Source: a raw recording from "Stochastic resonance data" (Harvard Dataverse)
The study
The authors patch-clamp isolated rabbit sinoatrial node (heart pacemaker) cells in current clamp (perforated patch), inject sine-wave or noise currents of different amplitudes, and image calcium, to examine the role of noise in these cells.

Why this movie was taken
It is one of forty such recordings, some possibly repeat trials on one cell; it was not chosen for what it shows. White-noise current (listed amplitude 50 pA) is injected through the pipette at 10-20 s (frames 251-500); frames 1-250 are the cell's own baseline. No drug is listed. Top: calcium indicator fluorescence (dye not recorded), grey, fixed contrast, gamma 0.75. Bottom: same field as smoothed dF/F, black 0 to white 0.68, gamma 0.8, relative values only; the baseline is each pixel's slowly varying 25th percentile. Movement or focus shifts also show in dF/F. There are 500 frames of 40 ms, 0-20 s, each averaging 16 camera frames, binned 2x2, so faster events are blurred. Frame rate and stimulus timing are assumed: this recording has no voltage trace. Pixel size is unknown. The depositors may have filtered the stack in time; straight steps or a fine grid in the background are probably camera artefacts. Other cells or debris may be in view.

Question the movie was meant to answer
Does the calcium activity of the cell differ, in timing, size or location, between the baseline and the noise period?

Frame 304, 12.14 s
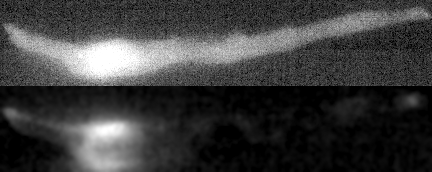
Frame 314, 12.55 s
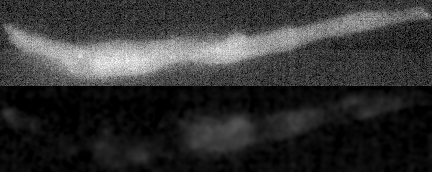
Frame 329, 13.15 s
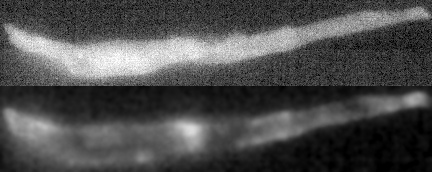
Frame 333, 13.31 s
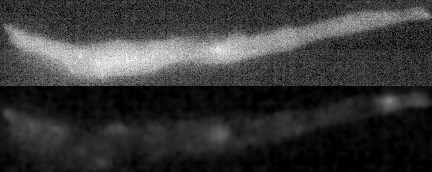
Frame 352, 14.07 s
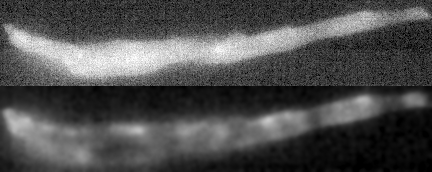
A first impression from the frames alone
Very large local releases precede a shared rise by about 0.2 s each time. Seen: the body release at 12.10-12.14 s precedes the shared rise peaking near 12.38 s. The mid-length and body releases ending at 14.55 s precede the rise at 14.75 s. The outer-arm release at 17.88-17.92 s precedes the rise at 18.08 s. The delays are about 0.16-0.28 s. Known: released calcium drives inward sodium-calcium exchanger current. Inference: a big local release may help trigger the next firing, as a delayed afterdepolarisation does. The strong baseline body releases at 0.96 and 3.85 s were not followed by a shared rise, so size or added noise may matter. Three cases can be chance when rises are frequent.

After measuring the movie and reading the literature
Local calcium flashes do not foretell whole-cell firing
In one heart pacemaker cell given electrical noise, a few big local calcium flashes came about a quarter of a second before a whole-cell rise, but no more often than chance predicts (4 of 19 flashes, about 7 expected).

First, what cannot be tested: recording 609 has no voltage trace, so whether a release depolarised the cell, or a depolarisation evoked the release, is not measured. The test that could be run, timing against shifted event times, came out against the claimed lead.

A pacemaker cell fires when its membrane depolarises, and exporting locally released calcium through the sodium-calcium exchanger can assist (established). The reader saw large local releases about 0.2 s before whole-cell rises and proposed that they help trigger firing.

The releases are there, in the body (frames 302-308 and 363-367), mid-length (360-363) and the outer arm (from 447). Full rises follow at 309, 369 and 449, so the succession is partly confirmed; the arm release is only two frames ahead. In two of three episodes a weak rise of the distant cell starts with the release or one frame before it; at 360 it is weak, and at 363 absent.

The delay is ordinary. There are 16 full rises in ten seconds. Of 19 large local events, four have a rise 3-8 frames later, against 7.2 by chance; merged into episodes, 3 of 14 against 5.3. Intervals unambiguously holding isolated releases, 13 and 17 frames, are typical. Weak shared jumps without an isolated release wait as long for the next rise as those with one. The test would catch a lead in 12 of 19 events with 93% power, but miss one in eight or fewer. No excess lead appears in 603, 605 or 610, where events are few; 615 and 618 are not testable.

Sixteen of 19 events coincide with a full rise, and local sites do not start first. That fits a common voltage drive, but under strict detection the coincidence falls to 2 of 6, chance level, so uneven whole-cell rises may account for much of it. Also against common drive, five of six baseline releases begin without a shared rise. I therefore hold common drive at about 50% and plain chance succession at about a third.

Averaging into 40 ms frames, possible filtering by the depositors and saturation (up to 8% of cell pixels) blur order within a frame and flatten peaks; they would not create a 0.2 s lead. Choosing three successes from a busy record could, and the reader flagged that.

The source paper already reports that noise makes large local releases more common and coupled to voltage; PMC3695077 describes releases leading into firing in beating cells. What remains here is a negative timing test in one cell.

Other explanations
1. Chance succession, releases and rises largely independent: about 33%. For: lead at or below chance in all settings; random times wait a median 8 frames and 39% fall 4-9 frames before a rise; strict detection shows no relation at any lag. Against: shared onset in 2 of 3 episodes; coincidence with looser detection. 
2. A large release triggers the next firing by exchanger current (reader's idea): about 10%. For: coupling is established in beating cells; f280 leads by 1.4 frames; a faint body spot at f301 precedes the f302 rise, about 1 SD only. Against: no excess lead; intervals unambiguously holding isolated releases are 13 and 17 frames, median 15; five baseline releases without a rise. Power with planted leads: 93% for 12 of 19, 64% for 10, 12% for 8, none for 6, so a minority effect is not excluded. 
3. Artefact or processing: about 7%. Movement, scatter or a camera step did not make the isolated releases (structured, inside the cell, camera step near f186). Scatter does lift background by a few percent, and uneven gain can make false 'local' events during rises.

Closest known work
PMC3695077 (opened, passages) is nearest to the claim: in rabbit sinoatrial cells, local releases grow through late diastole, merge into the next transient, and their mean period predicts cycle length. Differs: regular beating, small releases (about 7 µm, 44 ms), no injected noise. 
PMC13174630 (opened in part): same dataset; noise gives larger, more synchronised local releases coupled to voltage. Differs: no event-by-event lead found in the passages read. 
PMC8063038 (opened, passages): dormant guinea-pig cells; releases enlarge and synchronise as firing starts, under beta-stimulation/cAMP. 
PMC5612473, PMC6121616 (abstracts only). 
Left as new: only a negative timing test in one recording.

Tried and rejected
Circular-shift lead test, by event and by episode: no excess. Wait compared with the remaining wait at the same cycle phase: 7, 9, 6, 2 against null medians 9, 7.5, 5, 2. Sub-frame lead: none. Faint seed at f301: about 1 SD. Zero-lag coincidence as strong proof of common drive: withdrawn after strict detection removed it. A background autocorrelation meant to detect temporal filtering gave 0.99 at lags 1-3 and is uninformative, probably fixed pattern; filtering by the depositors remains possible. A check crashed on an edge event (f497), dropped in a check.

